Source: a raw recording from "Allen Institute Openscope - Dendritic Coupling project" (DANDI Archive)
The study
Awake, head-fixed mice, free to run on a wheel, watch a screen while a two-photon mesoscope records two depths of visual cortex at once. Mice were habituated to Gabor sequences and natural movies, whose patterns were violated in later sessions. The project asks whether coupling between apical dendrites and somata depends on how well visual input matches predictions.

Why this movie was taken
It is one excerpt of many recordings, not chosen for its content, from a session with reversed playback. Male mouse 635489 (Cux2-CreERT2;Camk2a-tTA;Ai93, 160 days), primary visual cortex, GCaMP6f in layer 2/3 pyramidal neurons (brighter when calcium rises). Left: nominal depth 42 µm, aimed at apical dendrites, possibly with upper somata. Right: 161 µm, aimed at cell bodies. Bright cells may ghost between panels. The 160 frames span 0 to 50.18 s, about 0.31 s apart, each averaging 3 raw frames (9.5 Hz); authors' motion correction and denoising; fixed contrast per panel, gamma 0.7; scale not recorded. Screen: 'flower' forward then reversed 0.7–9.8 s; 'Touch of Evil' reversed 10.8–19.8 s; 'flower' forward then reversed 20.8–29.8 s; 'Touch of Evil' reversed then forward 30.8–39.8 s; 'flower' forward 40.8–49.8 s; blank between. Recorded running speed 0 throughout.

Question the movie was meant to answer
Does calcium signal change in either plane, where and when, and does it relate to the movies, their playback direction or the other plane?

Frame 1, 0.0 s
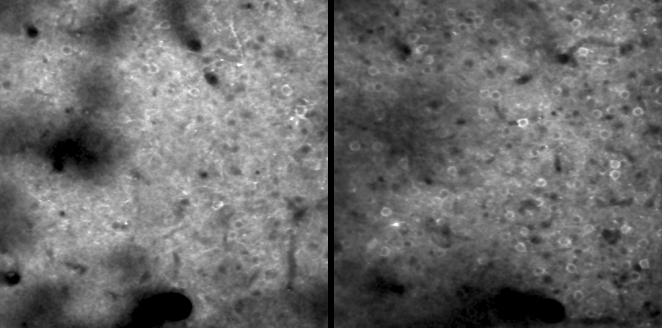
Layer 2/3 pyramidal neurons of mouse visual cortex are being sampled at two levels: their apical tufts near the pia, and their cell bodies more than 100 µm below. Visual input normally reaches the basal and proximal dendrites largely through layer 4, while feedback from higher areas lands heavily on the tufts in layer 1. Spikes and dendritic events let calcium in, and GCaMP6f brightens within tens to hundreds of milliseconds, then fades more slowly. Forward and reversed movies test whether the two compartments respond differently when familiar motion is violated.

At this moment the mouse is still and the screen blank, so this is a pre-stimulus snapshot. In the deep plane, somata appear as rings because the indicator fills the cytoplasm but is largely kept out of the nucleus. The shallow plane is mostly a felt of fine, unresolved neurites, with one thin process traceable near a vessel. Its few rings are probably upper layer 2 somata, or ghosts from the deep plane. Blood vessels lack indicator and block light, leaving dark gaps and shadows in both planes. A few somata and small processes outshine their neighbours, but one frame cannot separate ongoing activity from strong indicator expression.

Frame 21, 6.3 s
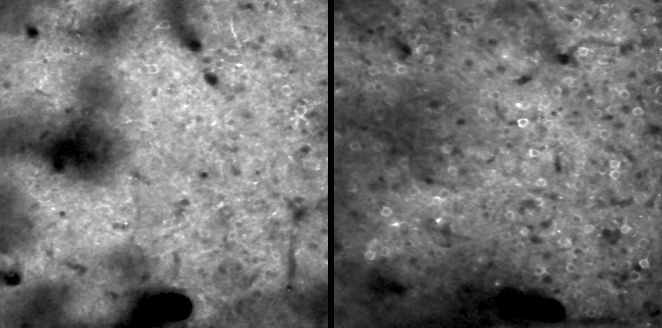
Layer 2/3 is responding sparsely: while the flower movie plays, different small sets of pyramidal cells take brief turns raising calcium, and most stay near baseline. In the deep plane, one soma flares strongly at 1.3 s, soon after clip onset, three scattered somata are bright at 2.2 s, another flares at 3.2 s, and at 5.0–5.4 s the brightest ring, its neighbour and one distant cell light up. By 6.3 s most of these have dimmed.

The most striking event is dendritic. At 2.8–3.2 s the thin process near the vessel brightens together with its branches, revealing an apical arbor that falls most of the way back by 4.1 s. Near-synchronous calcium across connected branches suggests a back-propagating spike burst or a regenerative dendritic spike more than one local synaptic input. The deep soma that peaks at 3.2 s does so a frame after the arbor is already at full brightness, so it is a weak candidate parent.

In the same frames, three short shallow segments away from this arbor light up with a loose cluster of small deep spots. Their positions differ, so ghosting is unlikely; the spots are probably dendrites cut in cross-section. They could belong to another neuron that crosses both planes. One presentation cannot tie any of this to playback direction.

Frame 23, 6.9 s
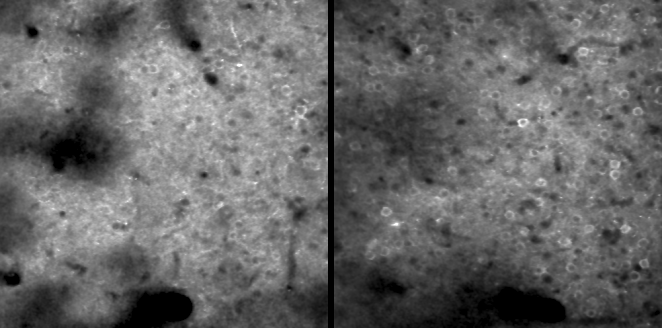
Layer 2/3 is between responses here: a few pyramidal cells finish their calcium transients while one new cell fires briefly, so activity keeps passing through small sets of neurons. In the deep plane, the cell in the middle of the field and a small bright body toward the lower left fade by 6.6 s, and another bright spot beside the brightest ring is nearly gone by 6.9 s. A soma at the lower left, already rising at 6.3 s, peaks at 6.6 s and is back near baseline one frame later. That fits a short spike burst cleared by pumps and buffers, with GCaMP6f decaying in a few hundred milliseconds. The brightest ring barely changes now, but it flared at 3.8 and 5.0–5.4 s, so its indicator is not saturated; strong expression probably explains its bright baseline.

The tuft plane shows only small spots and one short process flickering, with no branch-wide event. The lone somatic flash has no visible dendritic partner, but its tuft may be unlabelled here or out of plane. If the clip's two halves are equal, this is the reversed part, yet nothing marks a direction effect.

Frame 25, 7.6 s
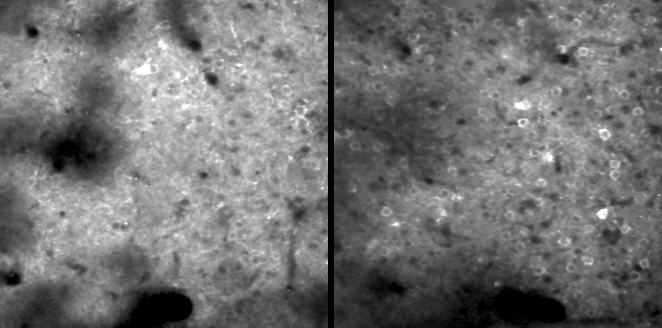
Layer 2/3 now enters a more collective response, with several neurons raising calcium within about 0.3 s rather than taking turns. In the deep plane, a cell just above the persistently bright ring starts to brighten at 7.3 s. By 7.6 s it is brighter still, and several scattered somata have joined it, two of them strongly. The neuropil also brightens by several percent across the whole field in both planes, not only around the active cells, suggesting activity in many fine dendrites and axons. Shared visual drive or a brief recurrent or arousal-related burst could produce this; zero running speed does not exclude a change in arousal.

The shallow plane joins at 7.6 s: one of two adjacent rings flares with a short process, while its neighbour stays near baseline. No deep cell flares at the matching position, so this is probably a genuine upper layer 2 soma, not a ghost. Patches nearby brighten too, but no extended arbor appears, so soma-tuft coupling cannot be judged. One such event in the presumed reversed half does not establish a direction effect.

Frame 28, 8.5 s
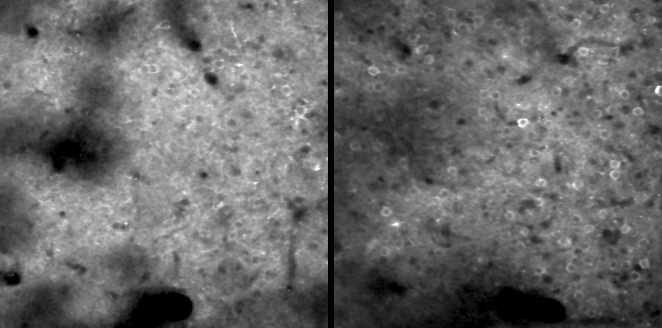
The collective response breaks up within about 0.6 s, and layer 2/3 returns to staggered firing by small groups. In the deep plane, two of the cells active at 7.6 s are near baseline by 7.9 s, while a third stays bright through 7.9 s and then fades. Neuropil also dims, as expected if shared drive has ended.

The persistently bright ring flares strongly at 7.9 s, then declines over the next two frames, much as it did at 3.8 and 5.0–5.4 s. It is therefore a repeatedly active neuron with strong expression. The cell just above it fades as it peaks, so the two were recruited in sequence, not necessarily through a connection. By 8.5 s, a cell at the field edge and another on the opposite side have brightened.

In the shallow plane, the probable upper layer 2 soma is at baseline by 8.2 s. Another patch peaks around 7.9–8.2 s, and small segments brighten briefly at 7.9 s, probably dendritic, without any traceable link to the deep cells.

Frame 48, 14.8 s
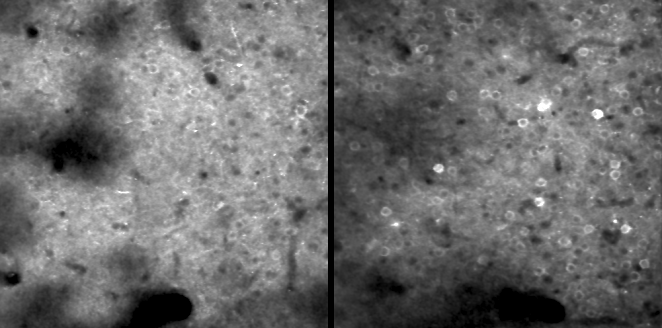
Layer 2/3 goes from near quiet, late in the flower clip, to dendritic activity and then two group responses during reversed Touch of Evil. At 9.5 s almost no deep soma is flaring. At 9.8 s, as the clip ends, a soma beside a vessel lights up, and again at 10.7 s. Three short shallow segments brighten at 9.8–10.1 and 10.7–11.0 s, the same ones as at 2.8 s and about as bright, but their deep spots reach only about a fifth of their earlier level. If one neuron supplies both sets, this event was largely confined to its tuft.

At 11.0 s, just after clip onset, about a dozen deep somata are active, one near the right margin intensely; most fade by 11.7 s. One of a neighbouring pair stays bright to 12.3 s and the other peaks at 12.6–12.9 s. Two distant cells fire at 13.9 s, one continuing into a second group of at least five somata at 14.8 s. The most intense lies diagonally above the persistent ring and is not the cell that preceded the ring at 7.3–7.6 s, which stays near baseline, as does the ring.

In the shallow plane, a probable upper layer 2 soma flares at 12.6 s and another short process is bright at 13.9 and 14.8 s, but no arbor lights up. Clip content and playback direction remain inseparable.

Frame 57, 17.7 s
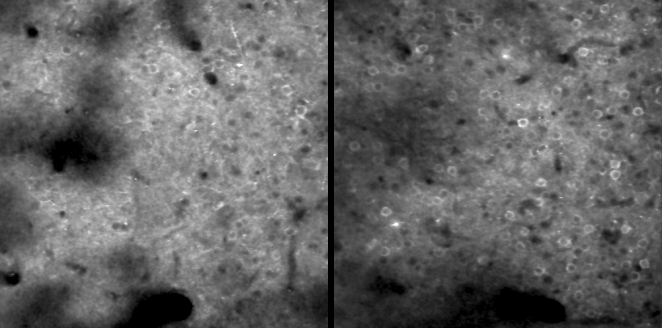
Layer 2/3 ends its collective response through a few staggered bursts and then falls near quiet, although reversed Touch of Evil is still playing. The somata recruited at 14.8 s mostly dim by 15.8 s, and the last, on the right, is near baseline by 16.4 s. Their slightly different decays suggest differing spike counts or burst end times. The persistent ring again stays steady.

At 15.8 s a deep soma beside a vessel flares intensely, then fades through 16.1–17.0 s, probably a strong spike burst; a few other scattered deep somata flare more weakly with it. The shallow plane brightens at the same position in the same frame and fades in step, so that signal is most likely a ghost, not a coupled tuft. A cell below another vessel brightens weakly at 16.4–16.7 s.

The short shallow process fades over a similar period to the somata, but without a visible connection this may be coincidence. Quiet during ongoing video suggests that particular scenes or internal state, rather than stimulation alone, recruit these cells.

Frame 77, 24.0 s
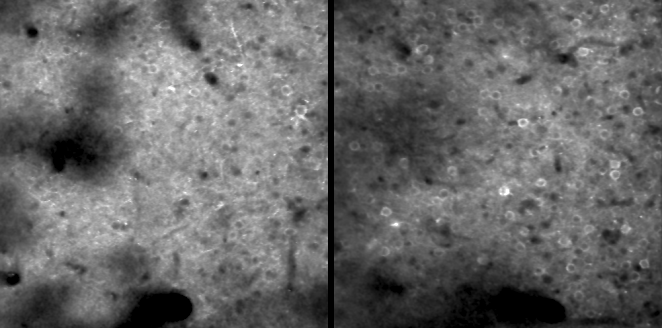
Layer 2/3 briefly recruits a group once more, then falls back to sparse, staggered firing as the flower clip begins again. Late in reversed Touch of Evil, at 18.6 s, about five scattered deep somata are bright together, including the cell diagonally above the persistent ring that also led at 14.8 s; the ring stays steady. All are near baseline by about 19.3 s, before the clip ends.

One deep soma peaks at 20.5 s, still in the blank, so flower onset did not trigger it. At 20.8 s another soma beside a vessel flares strongly with an edge cell, which coincides with onset; the edge cell is stronger still at 21.8 s. By 23.0 s the deep plane is quiet, and at 24.0 s a single different soma bursts.

In the shallow plane, short segments brighten at 20.5–21.8 s and a ring peaks at 21.5 s with nothing at its deep position, probably a genuine upper layer 2 soma. From 23.4 s another shallow patch stays bright, again unmatched below. The large ring with radiating processes does not change. The arbor seen at 2.8–3.2 s stays at baseline at 22.9–23.4 s, its matched moment in the clip, so the same scene does not reliably recruit it.

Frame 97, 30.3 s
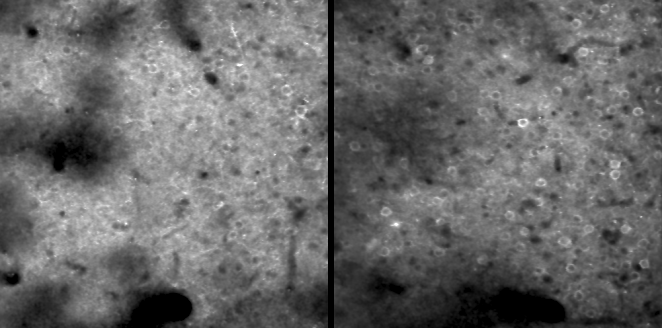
Layer 2/3 fires one small, brief group late in what is probably the forward half of flower, then falls nearly quiet. The deep soma active at 24.0 s is brighter still at 24.9 s, joined by one beside a vessel and one near the field edge; all are near baseline by 26.2 s.

The shallow patch lit since 23.4 s grows into a soma-sized body with a curving process at 24.9 s. No deep cell matches its position, so this is probably an upper layer 2 neuron or a thick apical branch point filling with calcium. It outlasts the deep group, staying bright until 26.2 s and fading by 26.8 s, as if its firing were longer or its calcium load larger. Fainter shallow patches do match active deep somata and are probably ghosts.

The persistent ring flares at 29.4 s, with a matching shallow ghost, and recovers by 30.3 s. At 28.1 s, close to its earlier response time in this clip, it stayed at baseline, arguing against strict scene locking. The shallow ring with radiating processes stays unchanged, so its brightness here reflects strong expression rather than a transient.

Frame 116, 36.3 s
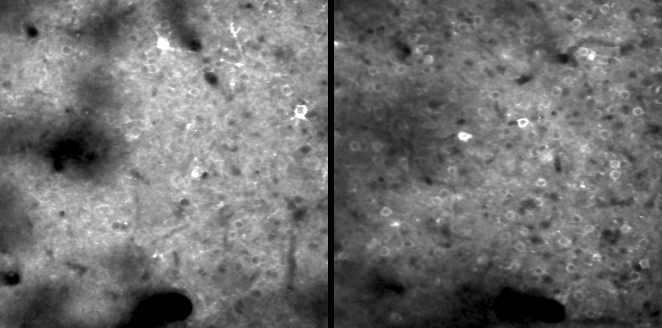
Layer 2/3 fires a few cells around the onset of reversed Touch of Evil, falls quiet at about 32–33.5 s, then recruits superficial neurons together with part of an arbor. At 30.6–31.9 s a few deep somata and shallow rings take turns. Deep firing resumes at 33.8 s, and at 34.4 s one ring of an adjacent shallow pair flares with short processes as a deep soma continues. At 35.0–35.3 s the shallow body that flared at 24.9 s does so again, showing that it responds in both clips; it is at baseline by 36.3 s.

At 36.0–36.3 s a shallow body beside a vessel brightens with radiating dendrites, as does the ring with processes, so its steady baseline was not saturated. Matching deep positions do not flare, making these probably genuine upper layer 2 neurons. The arbor of 2.8–3.2 s brightens only in part: its main process reaches under half its earlier level and its side branches barely change. That suggests a weaker event, or back-propagation that faded before the distal branches. Deep somata flare too, one intensely from 35.7 s, but none is traceably its parent.

If the clip's halves are equal, this follows the switch to forward playback by about 1 s. Scene content, arousal or chance could equally explain this single event.

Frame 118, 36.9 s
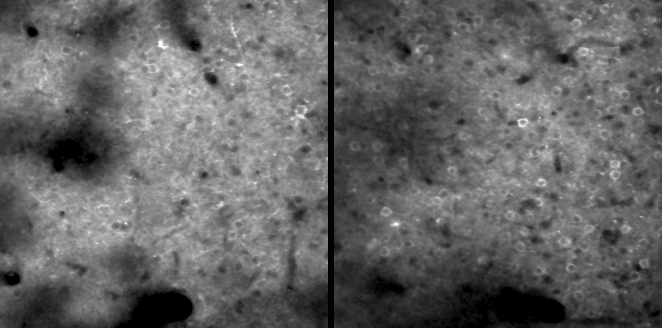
Layer 2/3 ends this joint event within about 0.6 s: no new cell clearly fires, and calcium falls in both planes while the video continues. The most intense deep soma falls to about 40% of its peak by 36.6 s and 20% by 36.9 s, and the one in the upper right pair fades on much the same schedule. The superficial ring with processes declines just as fast. Only the body beside the vessel dims more slowly, losing its visible dendrites and shrinking to an irregular bright remnant by 36.9 s; longer firing or a larger calcium load could explain that.

The arbor's main process also dims over these frames, leaving its usual faint line and one bright spot. Because only part of the arbor had brightened, this decline cannot show whether back-propagating spikes or a local dendritic spike caused it. Inactive rings and vessels hold steady, so a focus shift is unlikely. Overlapping decay does not establish soma–tuft coupling or a direction effect.

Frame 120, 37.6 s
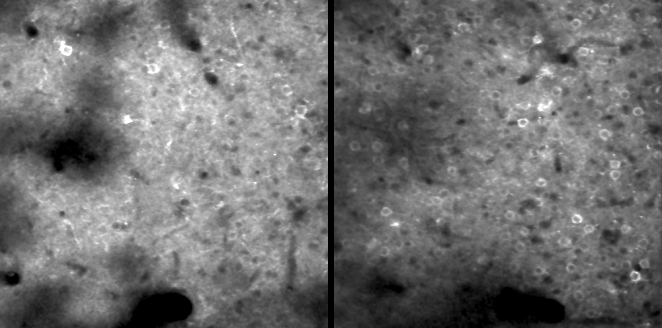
Layer 2/3 launches another collective response about a second after the last one peaked, this time recruiting mostly different neurons and spanning both depths. At 37.2 s nearly all cells are still quiet, but the deep cell diagonally above the persistent ring starts to brighten. By 37.6 s it is bright, with scattered deep somata, patches beside the nearby vessel and brighter neuropil, most clearly around this cell. It is the cell that joined the responses at 11.0, 14.8 and 18.3–18.6 s, also during Touch of Evil, and not the one that brightened early at 7.3 s. Its recurrence may mean a preference for this clip or high excitability; one slightly early frame does not give it a leading role.

In the shallow plane, a ring near the upper left, a compact body with a short process and one of an adjacent ring pair flare. Matching deep positions do not, so these are probably upper layer 2 neurons. The thin arbor stays faint, so it is not recruited by every collective event.

Common visual drive or an arousal-linked burst could explain this; presumed forward playback alone cannot.

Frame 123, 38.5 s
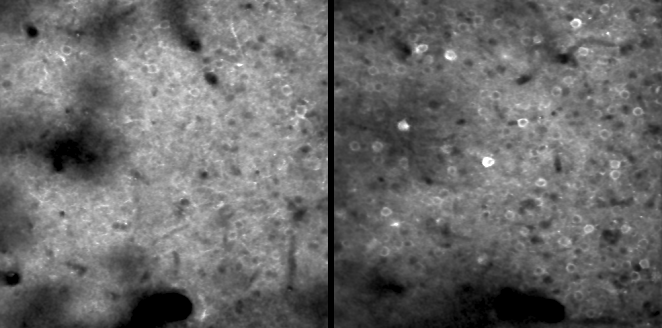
Layer 2/3 keeps this response going by passing it to new neurons, and activity shifts from both depths to mostly the deep somata. The deep cell diagonally above the persistent ring is already dim at 37.9 s, and its surrounding neuropil is fading. By then a soma beside the upper vessel has peaked, with calcium also visible in a thin neurite, probably a dendrite. A soma on the lower right flares for two frames and is near baseline by 38.5 s.

At 38.2 s several cells on the left and centre join. Two of these fade within one frame, while three others brighten further, all strongly. Such staggered timing fits cells responding to successive scene features, or a spreading recurrent burst, better than one synchronous pulse.

The superficial somata fall to near baseline by 38.2 s, but a short process just below the upper left ring keeps brightening until 38.5 s. It may be that neuron's dendrite holding calcium longer, or another cell's branch. A brief patch at 37.9 s matches the deep cell beside the vessel and is probably a ghost. A small branched process beside the large lower vessel lights at 38.2–38.5 s, probably dendritic, but the thin arbor stays faint. Strong deep firing again lacks a widespread tuft counterpart.

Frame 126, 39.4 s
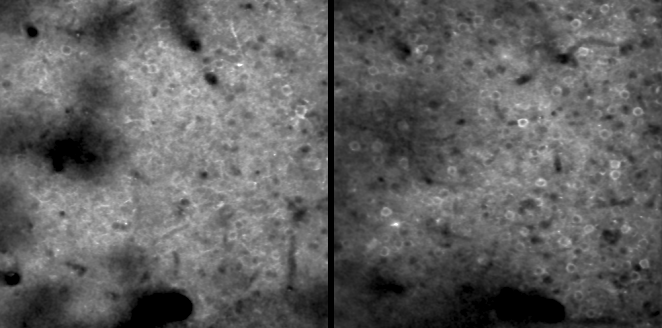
Layer 2/3 now shuts this response down: no new deep soma clearly joins, and within about 0.6 s the deep plane is near quiet. The soma right of the upper left vessel and the one at the upper right fall close to baseline by 38.8 s. The intense central cell and the leftmost one keep residual calcium at 38.8 s and lose it by 39.1 s. Such rapid falls suggest that firing largely stopped around 38.5 s, after which pumps and buffers cleared the calcium; the slower cells probably fired more or longer. The persistent ring holds steady, arguing against a focus shift.

Superficial processes at the upper left and beside the large vessel fade by 38.8 s. Near that vessel, another small patch brightens and peaks at 39.1 s, then disappears by 39.4 s, probably a local dendritic segment. The thin arbor stays faint.

Because quiet arrives before the clip ends at 39.8 s, screen offset cannot explain it; a scene change, recurrent inhibition or waning arousal could.

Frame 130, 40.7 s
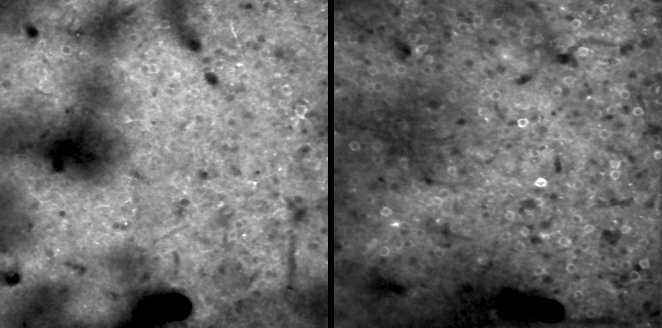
Dendrites, rather than cell bodies, carry the main activity as the screen goes blank. At 39.8 s three short shallow segments light up together, stay bright at 40.1 s, dim by 40.4 s and are nearly gone by 40.7 s. In the deep plane, a loose cluster of small spots appears over the same two frames with no bright soma among them. These are the same segments and the same spots that lit at 2.8–3.2 s, now without the thin arbor, so that arbor probably belongs to a different neuron. The spots are probably dendrites cut in cross-section, and their positions differ from the shallow segments, so simple ghosting is unlikely. One neuron with its soma outside both planes could supply both sets, filling with calcium through back-propagating spikes or a dendritic spike. The repeat makes it the best candidate so far for linked activity across depths, though no connection is visible and the pairing was loose at 9.8–11.0 s, when the segments lit with little below.

Video offset or spontaneous firing could trigger it. At 40.7 s a central deep soma flares strongly, another at the field edge more weakly, and a few shallow spots brighten. This coincides with flower onset at 40.8 s, but frame averaging leaves the trigger uncertain.

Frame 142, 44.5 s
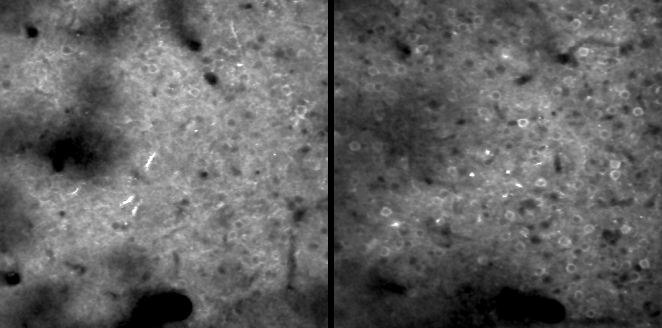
A neuron, or a small group, now fires a calcium event dominated by dendrites, after brief responses by a few somata. At 44.2–44.5 s several short shallow processes light up, as does a loose cluster of small deep spots. They are the same processes and spots as at 2.8–3.2 and 39.8–40.1 s. Such repeated pairing strengthens the idea of one active tree crossing both planes with its soma outside them, although no connection is visible. Its return during video argues against screen offset as a necessary trigger. A small deep body beside the cluster lights at 43.9–44.2 s but is already dim at 44.5 s, when the spots peak, so it is an unlikely parent.

Earlier, at 41.3 s, a new deep soma flares intensely as the central one fades. A process crossing beside the shallow ring with processes brightens until 41.6 s while the ring itself does not, so that branch probably belongs to another neuron. Most cells are quiet at 42.0 s. By 42.6–42.9 s about nine deep cells are active, a few of them brightly at 43.2 s; they dim by 43.9 s, when the shallow body beside the upper vessel brightens.

The thin arbor stays faint at 42.9–43.3 s, its matched flower moment, as it did in the second presentation. That scene does not reliably recruit it.

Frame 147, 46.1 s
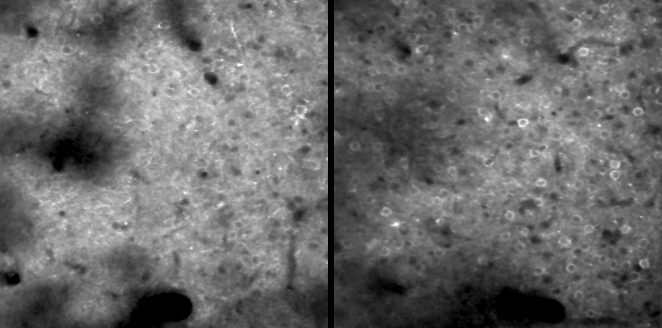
The dendrite-dominated event ends and activity passes to a few isolated neurons. At 44.8 s its deep spots have fallen to about a third of their peak and the shallow segments to about half; two segments are still clearly visible, the third dims sooner, and both planes are near baseline by 45.1 s. The near-common onset and similar decay still suit one tree crossing both planes. The slightly slower shallow decline might reflect a larger or longer calcium load in the tuft, but two unconnected sets of branches remain possible. The brightest small deep body at the lower left does not change at all, so it reports strong expression rather than firing.

A different small deep body flares at 44.8 s and fades through 45.1 s. A shallow ring toward the lower right brightens at 44.8 s, peaks at 45.1 s and is at baseline by 45.4 s. No matching deep cell flares, so this is probably an upper layer 2 soma firing a short burst. A shallow point, perhaps a local dendritic segment, peaks near 45.8 s, and a deep cell brightens at 46.1 s. Such scattered firing during continuous forward flower gives no evidence of a direction effect.

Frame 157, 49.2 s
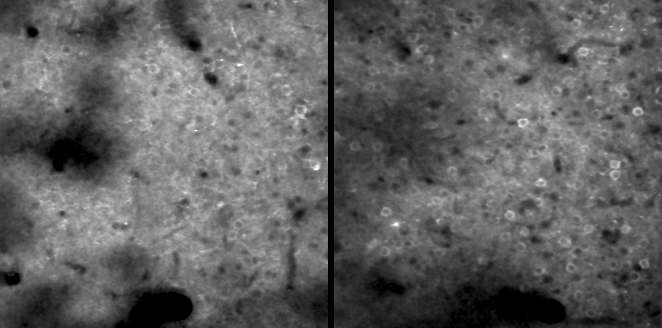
Layer 2/3 now moves from single-cell firing to two group responses, the second spanning both depths, then shuts down. At 46.4 s about nine deep cells are active together. At 46.7 s a deep soma on the right and one near the bottom flare; most are dimming by 47.0 s. The right-hand soma lies almost beneath the shallow ring with processes, which brightens only at 47.3–47.7 s. Their separate peaks identify two neurons, not a cell and its ghost.

At 48.3–48.6 s ten to twelve deep somata are active. In the shallow plane, a body below the vessel flares at 48.0–48.3 s with short dendrites but is back near baseline by 48.6 s, while another near the edge brightens further. Neither has a deep match, so both are probably upper layer 2 neurons. A thin process peaks with the edge cell at 48.6 s but fades within a frame, while the cell stays bright. It may be that cell's dendrite or another neuron's neurite; no junction is visible.

By 49.2 s the edge cell, and more weakly the deep soma beneath the ring, retain extra calcium. Quiet again precedes clip offset. The response came during forward flower, but one event cannot separate direction from scene or arousal.

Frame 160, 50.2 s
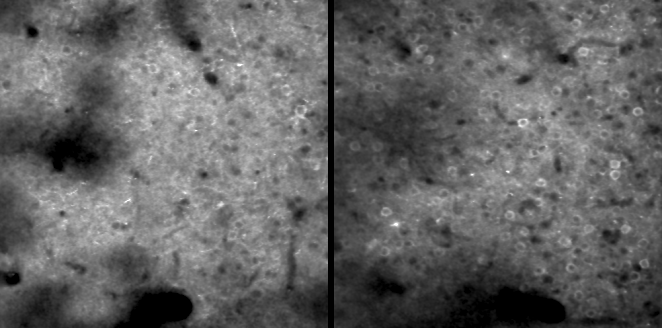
Activity passes from cell bodies to dendrites as the flower clip ends at 49.8 s. The superficial edge cell dims at 49.5 s and is near baseline by 49.9 s, so its burst has probably stopped, and the deep soma beneath the ring with processes fades too.

At 49.9–50.2 s small deep spots appear without a flaring soma, at the same places as at 2.8, 39.8 and 44.5 s. They reach roughly half their earlier brightness. Near the large shallow vessel the matching segments and a thin branch brighten only faintly, to about a fifth of their earlier level. This is the reverse of 9.8–11.0 s, when the shallow segments lit strongly and the spots barely did. If one neuron supplies both sets, calcium in its upper and lower dendrites usually rises together but not in a fixed ratio; two neurons remain possible. Three of these events begin close to clip offset, at 9.8, 39.8 and 49.9 s, but others do not, so an offset response is only a guess.

Overall, calcium changes sparsely and in brief bursts at both depths. This excerpt shows no consistent direction effect. It does show repeated co-activation of one set of dendrites across the two planes, but no soma traced to its tuft.

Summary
Layer 2/3 pyramidal neurons combine input to their lower dendrites with feedback to their apical tufts. Spikes or dendritic events admit calcium, which GCaMP6f reports after a short lag. Here the population worked sparsely: single cells or small groups brightened briefly, mostly returned to baseline within about a second, and then gave way to others.

Collective responses punctuated this firing at about 2.8–3.8, 7.6, 11.0, 14.8, 18.6, 36.3–38.5, 42.6, 46.4 and 48.3–48.6 s, often recruiting different somata. At most about a dozen detected deep cells were active at once, but they fired together more than independent cells would. Several responses ended while video continued, so stimulation alone did not sustain them. Probable upper layer 2 somata joined some, most clearly at 36.3 s, but 14.8 s was strongly somatic with little shallow activity.

One thin arbor brightened across its branches at 2.8–3.2 s, suggesting back-propagating spikes or a dendritic spike, and only partly at 36.3 s. Another set of dendrites, three shallow segments and a cluster of small deep spots, rose together at 2.8–3.2, 39.8–40.1 and 44.2–44.5 s. It rose mainly in its shallow part at 9.8–11.0 s and mainly in its deep part at 49.9–50.2 s. Resting rings and vessels stayed stable, so focus shifts explain little.

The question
Partly answered. Calcium clearly changes in both planes: in scattered deep somata (11.0, 14.8, 40.7 s), probable superficial somata (36.3 s) and dendrites (2.8, 44.5 s). No link to the movies is established. Collective responses occurred in both clips and during reversed and forward playback, with no consistent direction effect. Forward flower alone varied more than threefold, averaging about 5.5, 1.5 and 4.8 active deep cells over its three presentations, with switch times assumed. The thin arbor stayed silent at its matched flower moment in both later presentations. In a recording of this mouse from the day before, about ten deep cells also fired together during a blank screen, so such bursts do not need video. Between planes, one set of shallow and deep dendrites was strongly correlated (r about 0.87), while 14.8 s shows somata active without widespread visible tuft activity. No soma was traced to its tuft, so soma–tuft coupling is not shown.

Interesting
1. The paired shallow segments and deep spots probably belong to one neuron with its soma outside both planes. The same dendrites, recognised in recordings of this mouse from the day before and the day after, again rose together (r about 0.9). That they are dendrites and co-active is secure; one neuron is likely, two unusually synchronous neurons possible. The shallow-weighted 9.8–11.0 s event is notable because in layer 5 of the same area nearly all tuft events also appear in the soma, while many somatic events fade before the tuft (PMC6974354). A structural stack and the full session could test whether the ratio depends on playback direction.

2. The deep cell diagonally above the persistent ring joined responses at 11.0, 14.8, 18.3–18.6 and 37.6 s, all during Touch of Evil, and fired alone at about 4.4 s during flower. It may prefer that clip's scenes or be unusually excitable. Its recurrence is secure; the preference is a guess. Repeated presentations and single-cell stimulation could separate these.

3. Population responses were followed by quiet during continuing video, as at 39.1–39.4 s. Recurrent inhibition, scene changes or falling arousal could explain this. The quiet is clear, the mechanism unknown. Repeated clips with pupil tracking and interneuron imaging, then interneuron silencing, could separate these.

